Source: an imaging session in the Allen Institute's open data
# Inhibitory cells in a running mouse treat the flow of forward travel differently

When a mouse runs forward, the scene slides across each eye from front to back. The head-fixed mouse in this session ran for nine-tenths of 69 minutes and covered about 1.2 km on a disc, while fields of dots drifted across a screen in directions unrelated to its movement. Now and then the dots happened to move the way the world should.

Its parvalbumin (PV) interneurons, the main source of fast inhibition in cortex, distinguished those moments. In primary visual cortex (V1), they responded more strongly to moving dots the faster the mouse ran, except when every background dot streamed front-to-back. When the motion was noisy, front-to-back was instead the favourite direction of most PV cells in both V1 and the neighbouring lateromedial area (LM). And with nothing on the screen, PV activity was lower during fast than slow running in every area recorded. All of this comes from one session in one animal.

## The cells and the experiment

Most PV cells inhibit the cell bodies of nearby pyramidal neurons and are excited by those same neurons. Other work shows that their summed activity closely tracks that of the pyramidal population, and that they are themselves inhibited by somatostatin interneurons (Dipoppa et al., 2018, Neuron). A fall in PV activity therefore often means that the whole local circuit has gone quieter. Only PV cells were visible here, so every mechanism offered below is an inference.

The mouse was a five-month-old male with the calcium indicator GCaMP6s in its PV cells. It had no task and no reward. Four areas were imaged together, each at one site and two depths between 144 and 289 µm, roughly layer 2/3. There were 89 distinct cells: 25 in V1, 23 in LM, 27 in the rostrolateral area (RL) and 14 in the posteromedial area (PM). Another 34 apparent cells were faint copies from the partner depth and are not counted.

The mouse first saw small gratings that mapped receptive fields, then two minutes each of full-screen gratings, grey screen and black screen. Then came 2,024 one-second dot displays, all at one dot speed. Dots filled the screen, or only a small central patch, or moved one way in the patch and another way in the background. Their coherence, the share of dots moving together, was 100%, 60% or occasionally zero. Direction names assume the Allen Institute's usual screen convention.

Eighty-four cells had a receptive field, typically 27° wide in V1, 36° in LM and 39° in RL. The V1 and LM fields lay on or near the patch. The RL fields lay about 35° forward and below it, and the PM fields far above it, so those two areas saw mainly background. Differences between dot displays are given in points, one point being 1% of a cell's mean fluorescence, with standard errors across trials.

## Fast running fails to boost the V1 response to coherent front-to-back flow

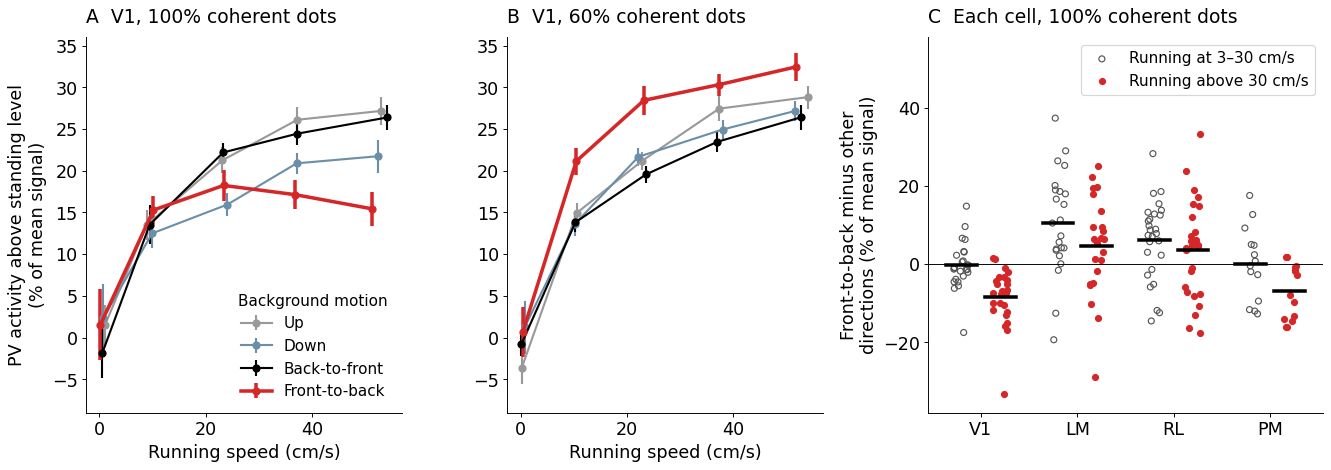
Once the mouse was moving, V1 PV cells grew more active with speed under seven of the eight kinds of moving background (four directions at two coherences). They gained 5 to 10 points for every extra 30 cm/s. The exception was fully coherent front-to-back flow, for which the response levelled off, with a slope of −2 ± 2 points (panels A and B).

At 3 to 30 cm/s, the cells treated this background like the other three directions, differing by −0.4 ± 1.3 points. Above 30 cm/s they responded 8.4 ± 1.2 points less than to the others, which removed about a third of what running otherwise added. Twenty-three of the 25 cells leaned this way. The gap opened 0.3 to 0.4 s after the dots appeared and widened until they vanished. PM cells also fell short at high speed, by 6.9 ± 0.8 points, although their responses to the other backgrounds declined with speed too. LM and RL cells continued to prefer front-to-back flow, LM by half as much as before (panel C).

The V1 shortfall appeared in both halves of the trials. It was 7.8 points after allowing for speed, pupil size and eye position. It did depend on the patch, reaching 17 points when the patch moved up or up-and-forward and only 1 point when it moved the opposite ways. The mouse itself also told this flow apart. It slowed by 5 cm/s when the flow ended, and less after the patch alone, whereas it held or regained its pace after other backgrounds.

It is tempting to say that cortex subtracts the motion it expects from running. Three observations argue against the simple form of that idea. First, at 60% coherence the sign reversed: front-to-back was the best background for V1, by 4.9 ± 1.1 points during fast running and 6.9 ± 1.3 at lower speeds. Second, coherent front-to-back motion inside the patch, over the cells' own receptive fields, excited them 5 points more than other directions did. Third, when the whole screen moved as one, front-to-back was not the weakest of the eight directions for V1, perhaps because the effects of centre and background offset each other.

Another guess is that coherent front-to-back motion recruits unusually strong suppression from the surround, and that fast running strengthens it. Somatostatin cells are plausible carriers, because running boosts their responses to large stimuli (Dipoppa et al., 2018). Such a circuit would discount self-generated flow without computing a prediction. Other work has likewise found that ordinary visual tuning combined with running can mimic prediction errors (Muzzu and Saleem, 2021, Cell Reports).

## PV cells share a preference for front-to-back motion, especially when it is noisy

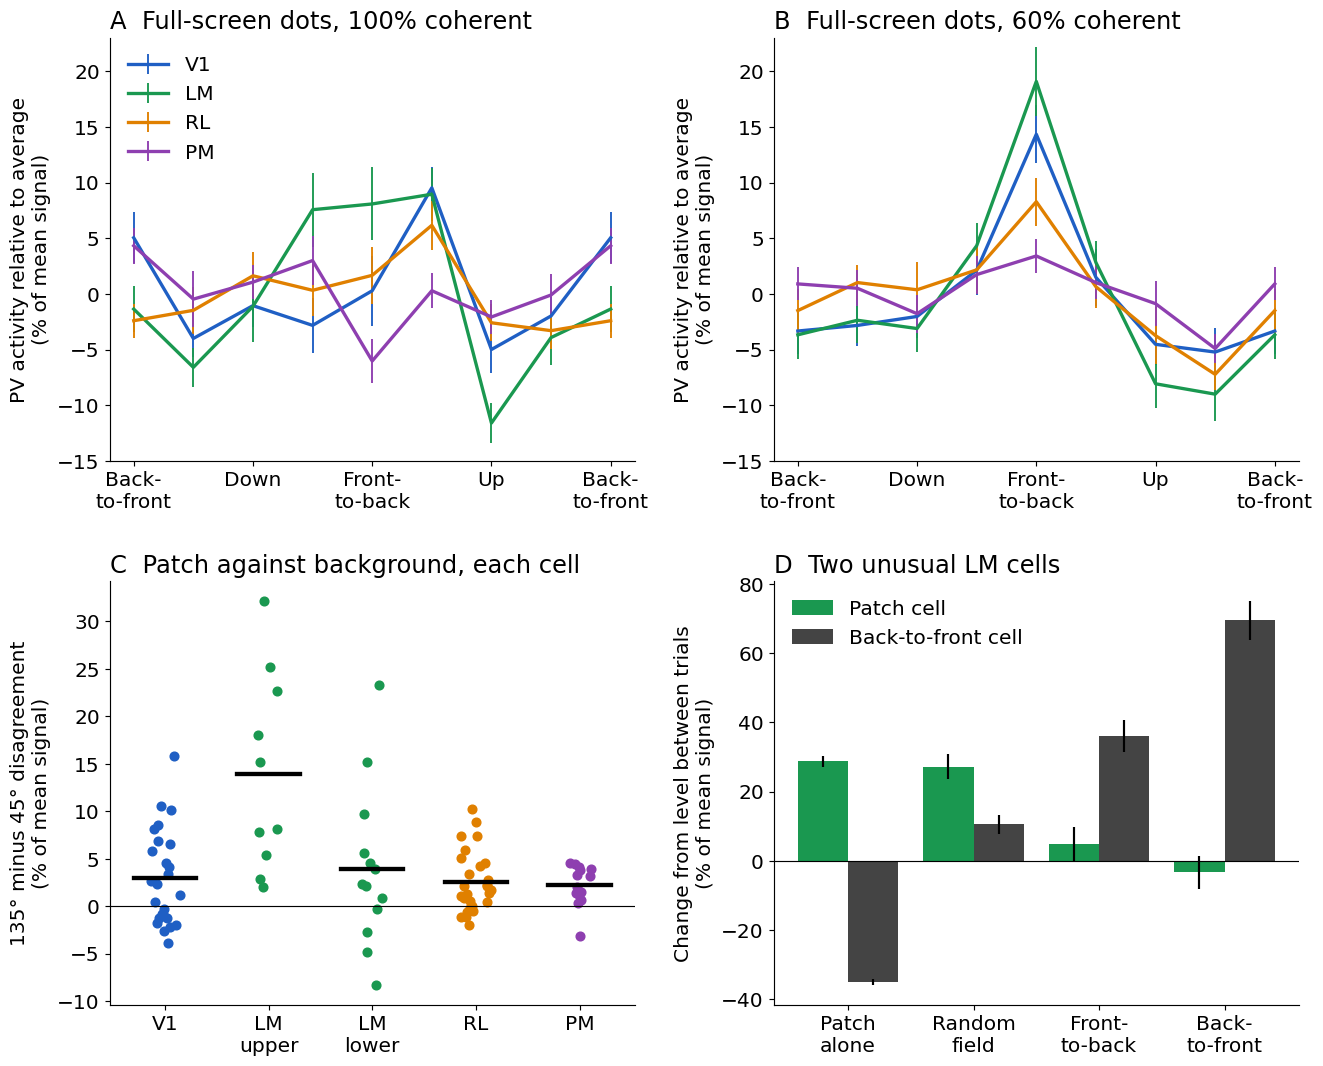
PV cells are usually described as broadly tuned. Here 74 of the 89 nonetheless had a direction preference for full-screen dots that exceeded chance, and in LM the preferences lined up. Taking both coherences together, 17 of the 21 tuned LM cells preferred a direction within 45° of front-to-back, where an even spread would give about five. RL leaned the same way, with 14 of 23 tuned cells near front-to-back, and PM did not, with 3 of 11.

Noise strengthened the bias (panels A and B). LM responded 9 ± 4 points more to front-to-back than to back-to-front motion at 100% coherence, and 23 ± 4 points more at 60%. In V1 the bias appeared only with noise, the same difference going from −5 ± 4 to 18 ± 3 points. Only 4 of 14 tuned V1 cells preferred a direction near front-to-back with clean motion, but 15 of 18 did with noisy motion. LM showed no front-to-back preference for full-screen gratings, although that direction was shown only seven times.

A cell that sums many neighbours loses their individual preferences and keeps whatever bias they share. The likely explanation is therefore that the excitatory input at these sites over-represents the flow of forward travel. There is a precedent in V1, where layer 2/3 pyramidal cells and VIP interneurons favour front-to-back gratings at low contrast but not at high contrast (Millman et al., 2020, eLife). Whether weak coherence and low contrast engage the same circuit is unknown.

## LM cells respond to a patch moving against its background

An object stands out when it moves differently from its surroundings. With coherent dots, LM PV cells responded 8.1 ± 1.2 points more when patch and background disagreed by 135° than when they disagreed by 45° (panel C above). Both sets of trials contained the same patch directions and the same background directions, so only the pairing differed. The effect was 7.9 points in each half of the trials and survived allowance for running and eye movements. Twelve of the 23 LM cells showed it individually, and one showed the reverse. Opposite motion also beat perpendicular motion, by a smaller 3.8 ± 1.5 points. This is no general-purpose object signal, however, because at 60% coherence it disappeared (0.8 ± 1.1 points).

The other three areas showed only 2 to 3 points. For RL and PM this is expected, since their receptive fields missed the patch. V1 did see it. From V1 PV activity, the patch's direction could be identified on 55% of held-out trials, against 36% from LM and 25% by chance. Large and small disagreements could be told apart from either area, on 82% of trials from LM and 73% from V1, against 50% by chance.

The effect averaged 14 points in the upper LM cells, at 153 µm, and 4 points in the lower ones, at 289 µm. The upper cells also tended to prefer noisy motion and the lower cells coherent motion. With only ten and thirteen cells, this depth difference is a lead for other sessions to test.

More generally, agreement among the dots tended to reduce PV activity. In the patch-and-background displays, 43 cells responded less to 100% than to 60% coherence, and 23 responded more. In V1 and RL, though not in LM as a whole, a fully coherent screen gave about 7 points less than a fully random one. Suppression between neurons that prefer the same direction would explain both results. Uniform motion would engage it most, and either noise or a conflicting patch would relieve it.

## Gratings push V1 PV cells below their resting level

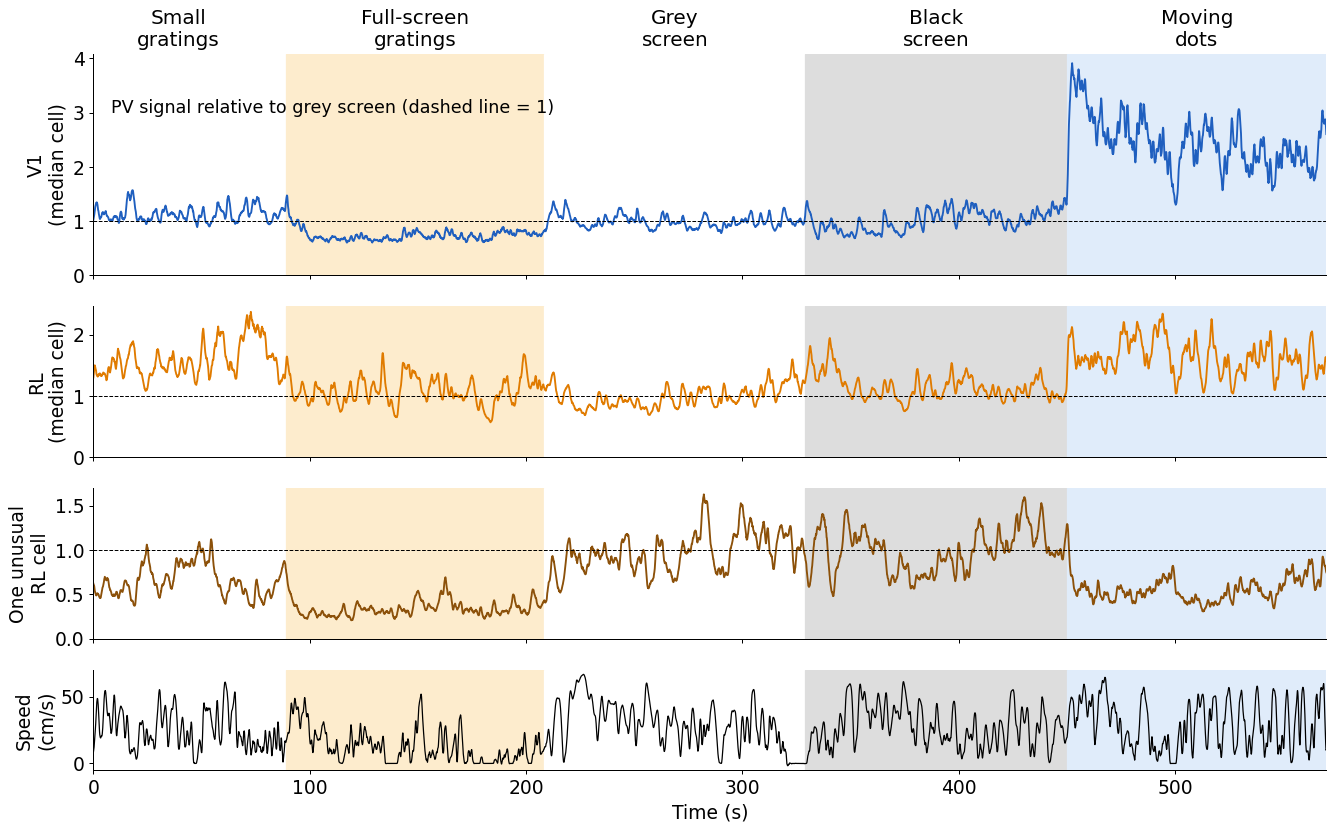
Full-screen, high-contrast gratings are a standard way to drive visual cortex. The first one raised the V1 PV signal by 26%. Over the next ten seconds, however, the signal sank below its blank-screen level, and it stayed there for the rest of the two minutes. The median cell sat at 0.80 of its level on the grey screen that followed, and 21 of 25 cells were below that level. Each new grating produced only a ripple of a few per cent. When the gratings stopped, the cells overshot to about 1.4 times the grey level within ten seconds.

The mouse ran more slowly during the gratings, but at matched speeds the ratio was still 0.72 to 0.80. The depression was clearest in V1. The corresponding ratios were 0.96 in LM, 1.16 in RL and 1.12 in PM, although at matched speeds LM too was depressed, to 0.83–0.94. The gratings came in a single block, so the fall and rebound were each seen only once.

Dots had the opposite effect. In their first two minutes they held V1 cells at 2.3 times the grey level, easing to 1.7 times by the end, perhaps partly through bleaching. Every V1 cell was more active under dots than under gratings, typically threefold. Size alone did not suppress these cells, since 24 of 25 responded more to a full screen of dots than to the patch.

A grating is the extreme case of a pattern that is the same everywhere. It may recruit enough somatostatin inhibition and adaptation to withdraw excitation from the upper layers, taking the PV cells down with it. The dots also flashed on from a dark background, so changes in brightness may account for much of their advantage.

## PV activity usually peaks during slow running

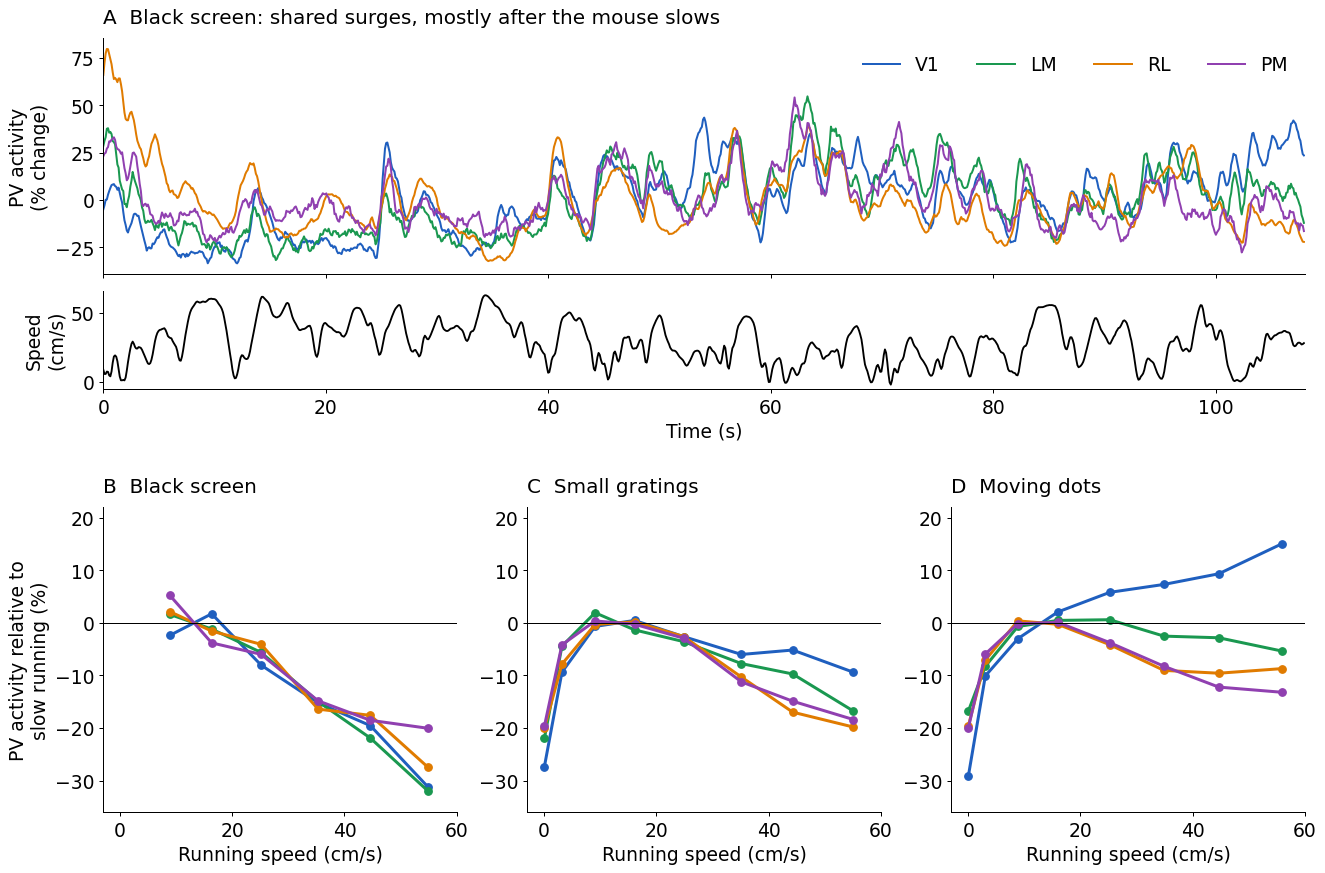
Running is generally reported to increase PV activity (Pakan et al., 2016, eLife). Compared with standing still, it did so here. During the dots, 84 of 89 cells were more active at 5 to 20 cm/s than at rest, typically by 20 to 41% depending on the area.

This mouse spent much of its time far above that speed, and there the relation reversed (panels B to D). On the black screen, the median cell was 23% less active above 40 cm/s than at 5 to 20 cm/s, and 77 of 89 cells declined. The decline was 19% on the grey screen and 14% during the small gratings. Under dots it persisted in PM (12%) and RL (9%), although pupil size and eye movements could account for about half of it in RL, and both areas stayed above their standing level. Only V1 switched sign. Its cells lost 24% with fast running on the black screen and gained 12% under dots.

Brain movement or blood flow can dim fluorescence during running. But inactive fluorescent specks in the PM field changed by only 2% between slow and fast running on the black screen. The cells' decline also lagged speed by about a second, as a calcium signal should. Arousal could not be measured in the dark.

Earlier work found that running slightly lowers the baseline of PV cells shallower than 300 µm while increasing their visual responses (Dipoppa et al., 2018). All the cells here lay in that range. Two opposing influences would explain the curves: a gain on visual input, strongest in V1, and a background drive that peaks during slow, halting movement and fades in a steady run.

## Without a stimulus, PV cells surge together when the mouse hesitates

PV activity was dense. Single cells fluctuated continuously and did not produce isolated, rare transients. The skewness of their signals, a measure of how far rare large events dominate, was typically 0.9 on blank screens. About half of pyramidal cells exceed 2.7 in published data (Dipoppa et al., 2018).

The recognisable events belonged to the population (panel A above). In 228 s of grey and black screen there were 33 surges of at least 15%, about nine a minute. A typical surge raised the population signal by 26%, lasted 1.7 s at half height and involved a rise in 87% of the cells. Shifting the cells' records against one another in time never produced more than three. In the 1.5 s before 88% of surges, speed had been below 15 cm/s, which was true of only 50% of all moments. The signal typically peaked as the mouse sped up again.

On the black screen, pairs of cells correlated at 0.29 within an area and 0.21 between areas. Removing the influence of speed left 0.23 and 0.12. Within an area, pairs that fluctuated together on the black screen also tended to share trial-to-trial fluctuations under dots (r = 0.47 across pairs). More weakly, they shared stimulus preferences (r = 0.28, with chance below 0.15).

These cells therefore seem to receive both a widespread signal tied to changes of pace and a local input that operates with or without vision. The widespread signal could be a motor command, a postural adjustment or a burst of arousal. Rapid eye movements often accompanied the slowdowns on a lit screen, but the surges continued when there was no pattern for the eyes to sweep across.

## A few cells break from their neighbours

Two LM cells at the same depth had nearly opposite interests (panel D of the second figure). One dim cell, with its receptive field on the patch, rose 27 points for the patch alone and 25 for a screen of random dots. It barely changed for a coherent screen (−3 points). Large stimuli weakened its response when their motion agreed, as the suppression proposed above would predict.

The other cell wanted coherent motion in the direction least typical of forward travel, as did one more cell at that depth. It rose 66 points for back-to-front flow, 35 for front-to-back flow and 10 for random dots. The tissue immediately around it had no such preference, so the signal was its own. At least some PV cells therefore seem to sample their inputs selectively.

Four other cells, one in each area, were more active on blank screens than under either kind of large pattern. They fell to 34–53% of their grey-screen level under gratings and to 55–72% in the first minutes of dots. The RL example, shown in the third figure, ran against its neighbours over the session, correlating with them at −0.34 where the typical cell reached +0.63. All four still gave small responses to each field of dots, so a slow suppression seems to sit beneath a fast excitation. Three regained their resting level by the end, through either adaptation or a drift in focus. They could be a distinct PV subtype, but nothing here identifies them.

## What this suggests

In this mouse, large fields of dots drove PV cells strongly: in V1 a full screen gave 19 points more than the patch alone. The pattern of motion and the animal's speed then shaped that drive. Uniform motion trimmed it in V1 and RL, conflicting motion raised it in LM, and in V1 and PM coherent front-to-back flow became the weakest background at high speed. The most direct test of the proposed circuit would be to record somatostatin cells under the same dots. If they supply the suppression, they should be most active just where V1 PV cells fell short, during fast running through coherent front-to-back flow.

